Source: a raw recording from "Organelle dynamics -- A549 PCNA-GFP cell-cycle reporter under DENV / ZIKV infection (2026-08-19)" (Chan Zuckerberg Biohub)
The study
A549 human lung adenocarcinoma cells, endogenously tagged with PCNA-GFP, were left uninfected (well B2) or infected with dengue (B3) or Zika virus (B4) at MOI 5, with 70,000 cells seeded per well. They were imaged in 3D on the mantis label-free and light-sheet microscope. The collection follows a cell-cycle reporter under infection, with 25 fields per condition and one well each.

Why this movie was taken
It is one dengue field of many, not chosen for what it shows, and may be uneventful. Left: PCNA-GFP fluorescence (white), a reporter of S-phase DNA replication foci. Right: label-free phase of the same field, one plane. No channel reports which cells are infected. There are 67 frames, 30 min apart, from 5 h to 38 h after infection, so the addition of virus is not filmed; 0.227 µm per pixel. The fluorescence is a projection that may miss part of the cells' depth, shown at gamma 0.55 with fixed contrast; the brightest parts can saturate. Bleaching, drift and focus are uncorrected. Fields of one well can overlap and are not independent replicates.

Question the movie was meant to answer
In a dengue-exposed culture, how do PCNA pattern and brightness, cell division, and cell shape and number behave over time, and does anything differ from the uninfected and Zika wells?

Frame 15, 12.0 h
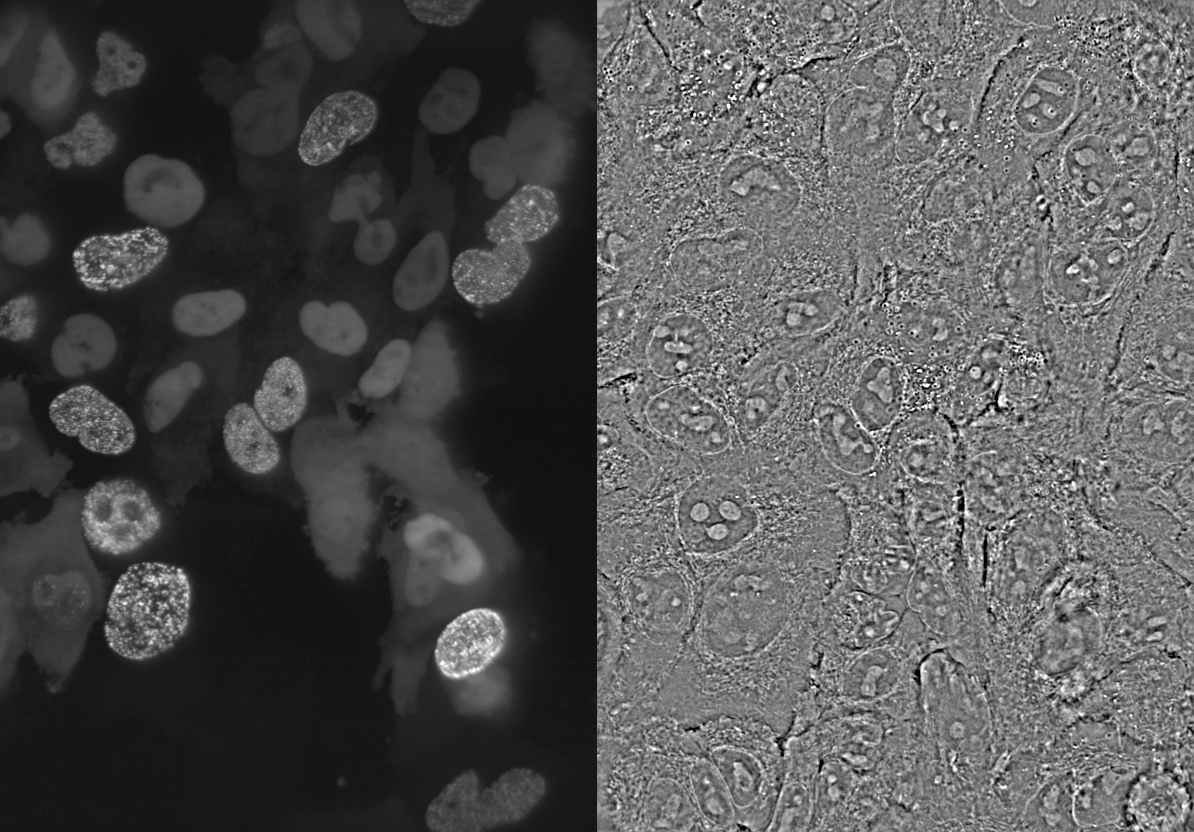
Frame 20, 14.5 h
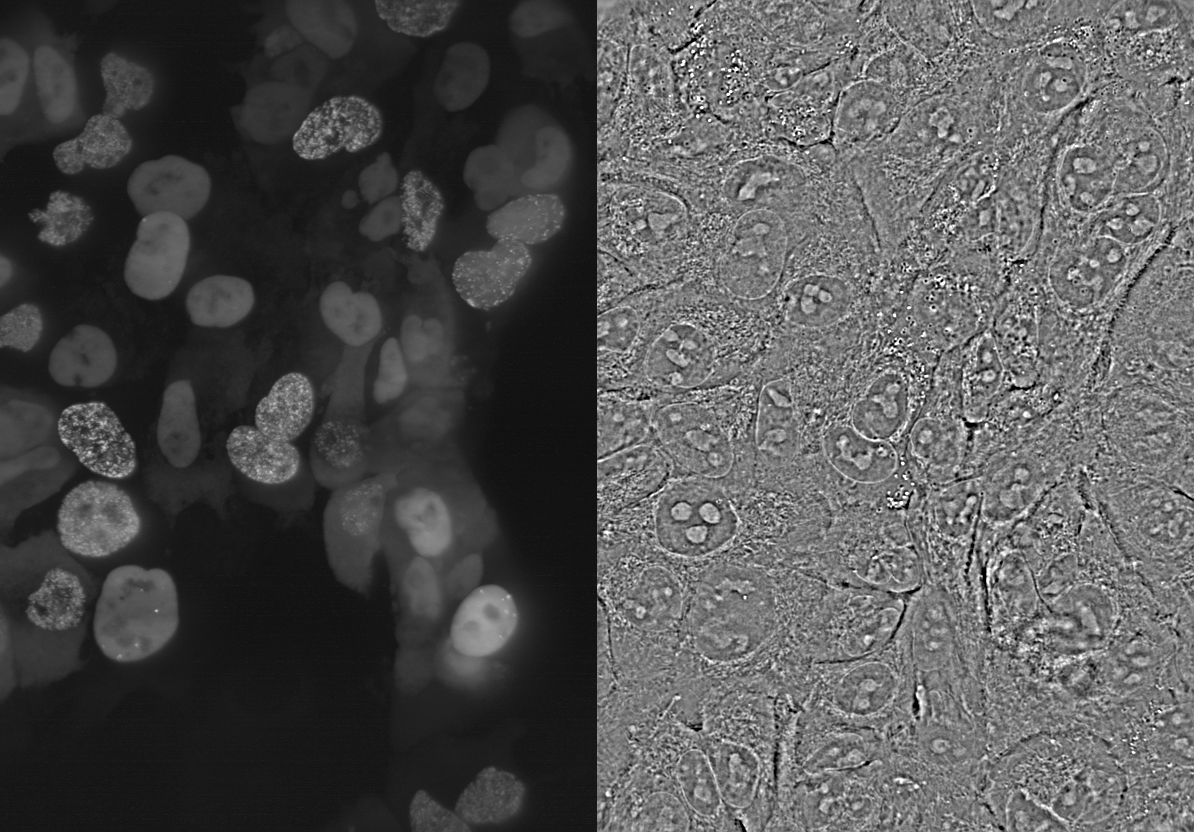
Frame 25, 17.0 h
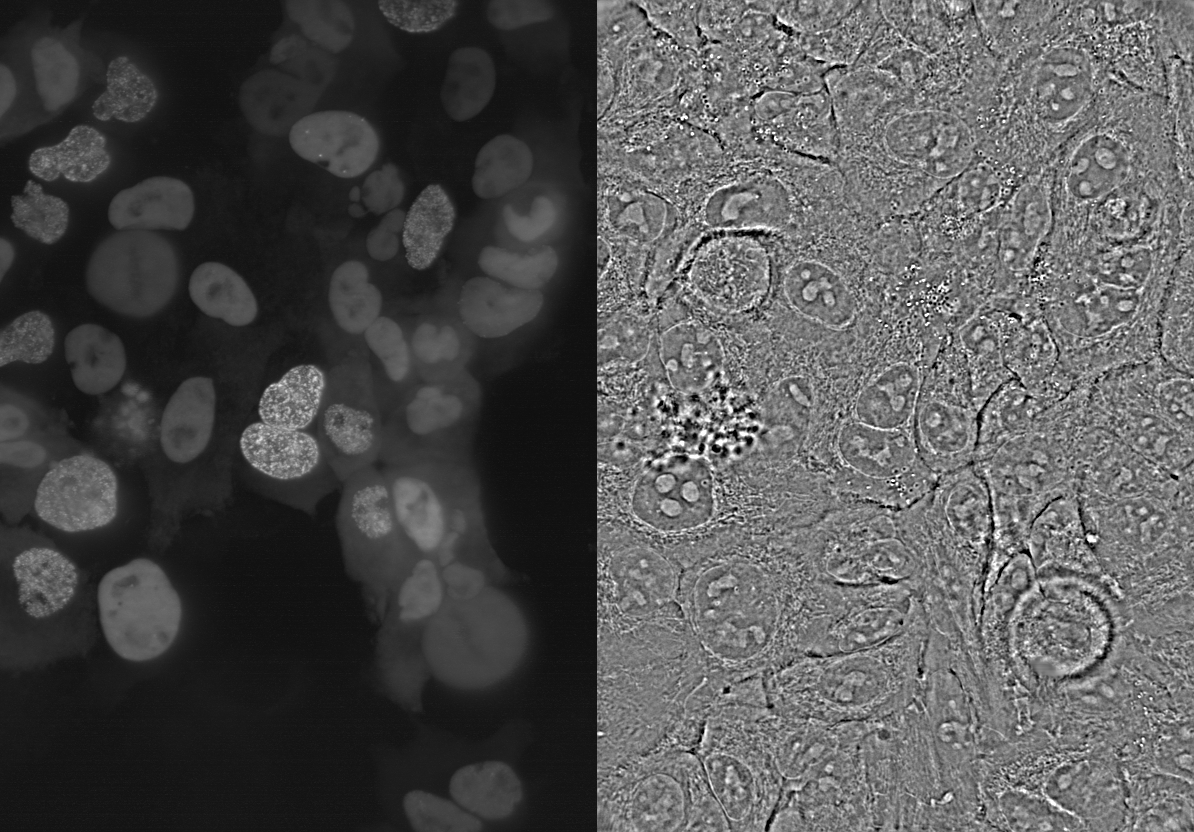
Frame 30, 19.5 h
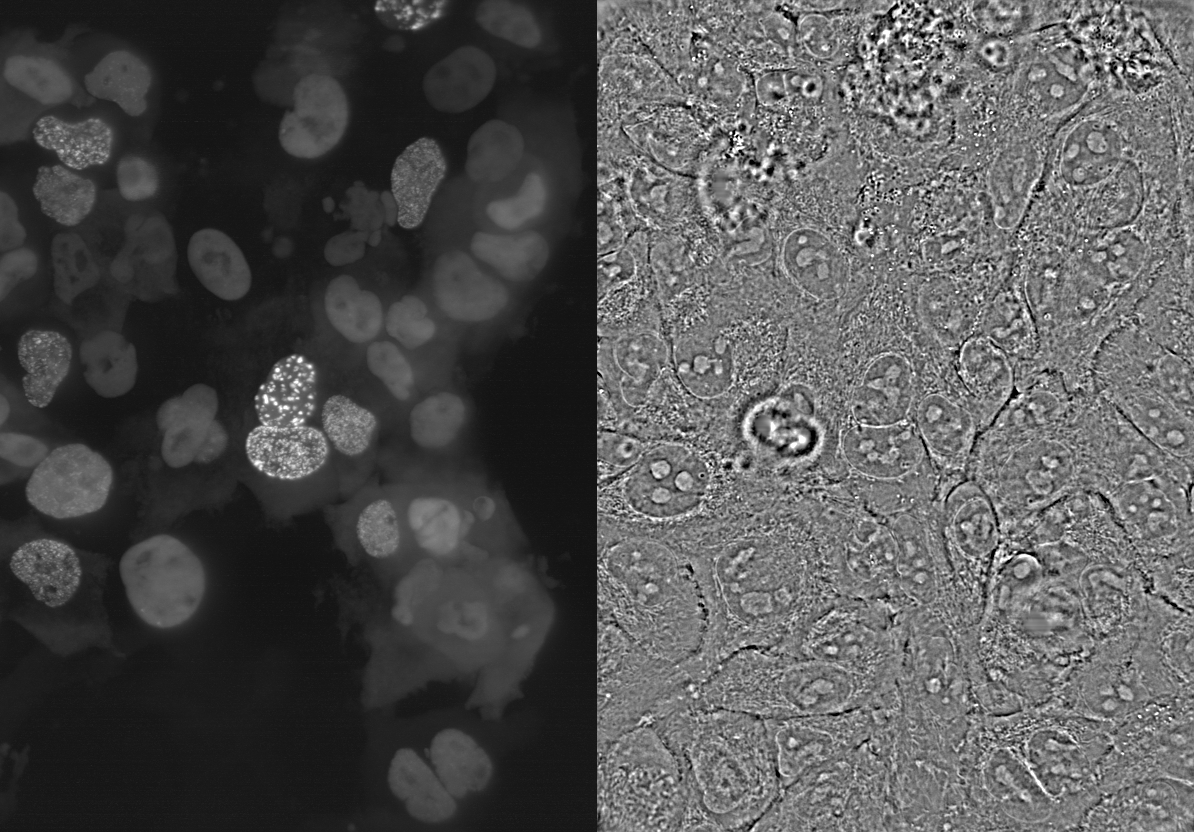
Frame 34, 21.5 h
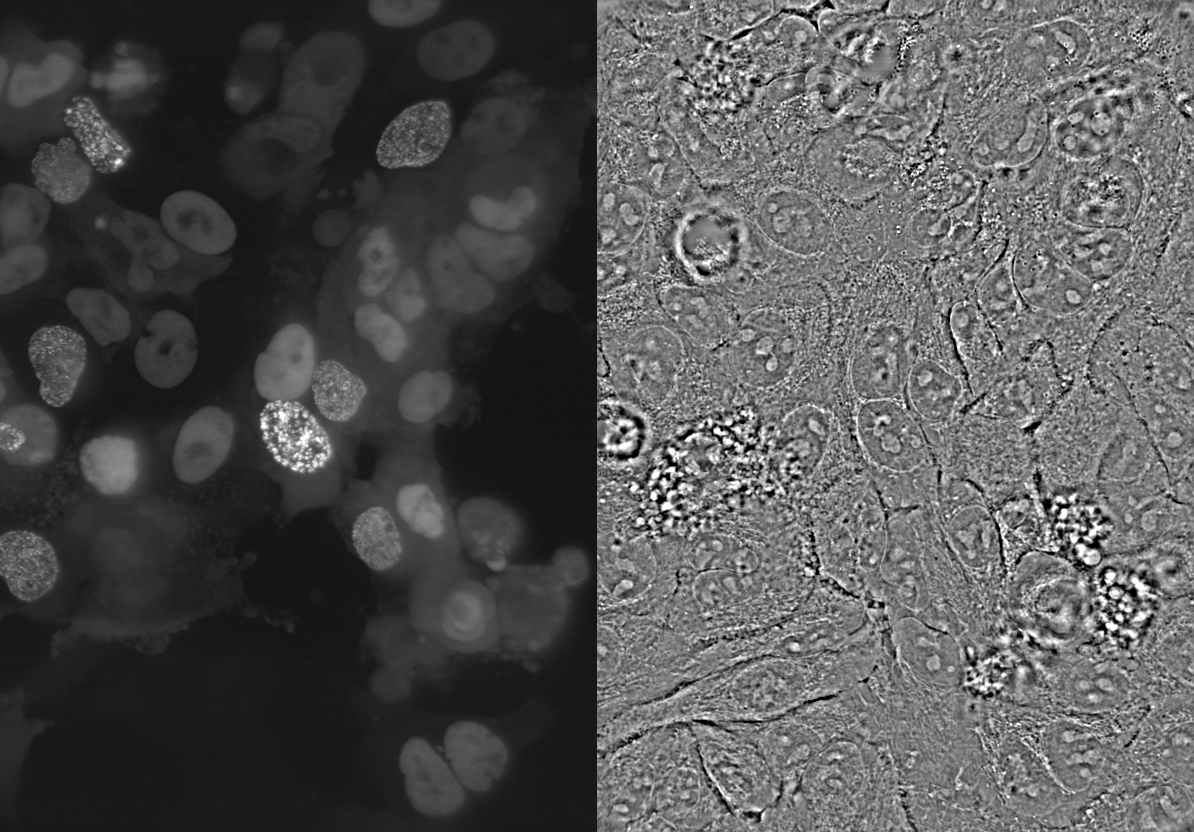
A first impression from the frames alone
A second probable sister pair, born about 1 h later, waits about 22 h in G1 and then enters S within 30 min of each other. Seen: two adjacent nuclei can be followed without foci from about 18 h until dense foci appear at 34.0 and 34.5 h. Inference: traced back through the diffuse-PCNA period, they fit the daughters of the 11-11.5 h division. If so, two mothers side by side with similar G2 lengths gave one pair a G1 near 4 h and the other a G1 near 22 h, alike within pairs and unlike between them. That resembles a decision between proliferation and quiescence made in the mother, and would mean long-G1 cells resumed cycling rather than being arrested by dengue.

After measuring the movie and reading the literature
Sister cells waited 23 hours, then replicated together
In one of eight sister pairs followed, two cells in a dengue-exposed dish paused about 23 hours and then began copying their DNA within half an hour of each other; long pauses also occur without virus, and three of the eight pairs did not match.

Tests that came out against the claim or could not be run come first. Three of eight traced sister pairs do not match, including both pairs in the only other dengue field opened (G1 7.0 versus 15.5 h, and 6.5 versus 9.0 h) and one uninfected pair (about 13 h versus at least 27 h). For the four uncensored pairs outside the main movie, sisters are no more alike than shuffled cells (p = 0.48). Infection, p21, CDK2 and cell membranes are not marked, so the mother-decision mechanism and any role of dengue are untested.

The observation itself holds. The mother loses its foci by about frame 11, releases PCNA at frame 13 and is two joined telophase cells at frame 14 (11.5 h). Both daughters can be followed, least surely at frames 15-18. Their foci index stays at 0.02-0.07, then jumps above 0.2 at frames 59 and 60, so G1 was 22.5 and 23.0 h. The neighbouring pair, born one hour earlier, entered S after 3.5-4 h and left S together at 33.0 h. The projection could delay detection of faint foci by about a frame, but could not produce this change.

Over all eight pairs, four entered S within 0.5 h of each other: the two in this movie and two uninfected pairs (9.5/10 and 6.5/7 h). In one more uninfected pair neither sister entered S for at least 28.5 h. Shuffling gives p = 0.0006 for all eight and 0.04 without the two pairs that prompted the claim; tied censored values, pooled wells and choice of traceable pairs flatter both. I read this as the known, imperfect similarity of sisters.

A long G1 is not peculiar to the dengue well: three of eight uninfected daughters waited at least 27 h. That a long-G1 cell can resume cycling is seen in this one pair. Two local rivals remain: no clear border separates the nuclei around frames 44-52, though a cleft followed division; and a touching neighbour died at 33.0 h, just before both entered S.

The record has no paper. The nearest study opened, PMC5364389, counts both-arrest and one-arrest sister outcomes in unperturbed RPE1 cells and links them to p21 from the mother. PMC6423720 reports sister correlation, and PMC5464964 frequent divergence. I found no dengue or A549 version. Only the setting is new.

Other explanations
1. Shared cytoplasm (incomplete cytokinesis or fusion) synchronises the pair, about 10%. For: no clear border between the nuclei around frames 44-52, which overlap in the projection could also give. Against: a dark cleft at frames 15-17, 30 min offset, nuclei moving apart by frames 63-67. A membrane marker is needed and not supplied. 2. Shared local trigger, about 7%: touching neighbour N3 dies at frame 57 (33.0 h), 1-1.5 h before both enter S. One event; not tested against other deaths. 3. Coincidence of two cells, about 5%: cannot be dismissed for a single pair, given 3 of 8 mismatches. 4. Dengue-imposed G1 delay, about 3%: not needed, since 3 of 8 uninfected daughters waited >=27 h, but not excluded because infection is unmarked. 5. Lineage swap: unlikely after continuous tracking; weakest at frames 15-18.

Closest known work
Nearest: PMC5364389 (opened; hTert-RPE1): sister G1 lengths correlate R=0.53, sister p21 R=0.81; of 64 mitoses both sisters cycle in 70%, both arrest in 16%, one arrests in 14%; arrest factors proposed to act before mitosis. Same: sister agreement, twin and single long G1, no virus. Differs: cell line, no p21 reporter here, dengue-exposed well. PMC6423720 (opened): phase durations strongly correlated between sisters in every cell type tested, citing Froese 1964, Minor & Smith 1974, Sandler 2015. PMC5464964 (opened): endogenous PCNA reporter; 68% of sisters had distinct cyclin D1 kinetics and different G1, like the mismatched pairs here. PMC10359942 (abstract only): mother state biases daughter quiescence under glucose withdrawal. No dengue or A549 PCNA sister study appeared in checks. Left as new: only the setting, one pair in a dengue-exposed A549 well.

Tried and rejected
Automatic S-entry tracking was too fragmented for lineages. Automatic counts of smooth runs >=20 h: 5 of 35 long tracks in main, 2 of 27 dengue 0128, 0 of 6 uninfected 0077, 3 of 22 uninfected 0135, 0 of 12 Zika; too fragmented to compare wells. A possible third pair in 0077 (S entry frames 60 and 62) was dropped because its birth was not verified. Two pairs in uninfected 0135 (mothers at frame 5) and other divisions in main could not be traced through diffuse PCNA and are uncounted; this favours clear cases. The first dengue 0128 tracking swapped neighbours and was corrected by eye. N3 (S at 25.0 h after at least 20 h smooth) has no filmed birth. Left-hand neighbours entering S together near frame 9 left S at different times: one at frame 31, the other still with foci at frame 46; their birth is not filmed, so kinship is unknown. Not run, no data: infection stain, p21/CDK2 reporter, membrane marker.

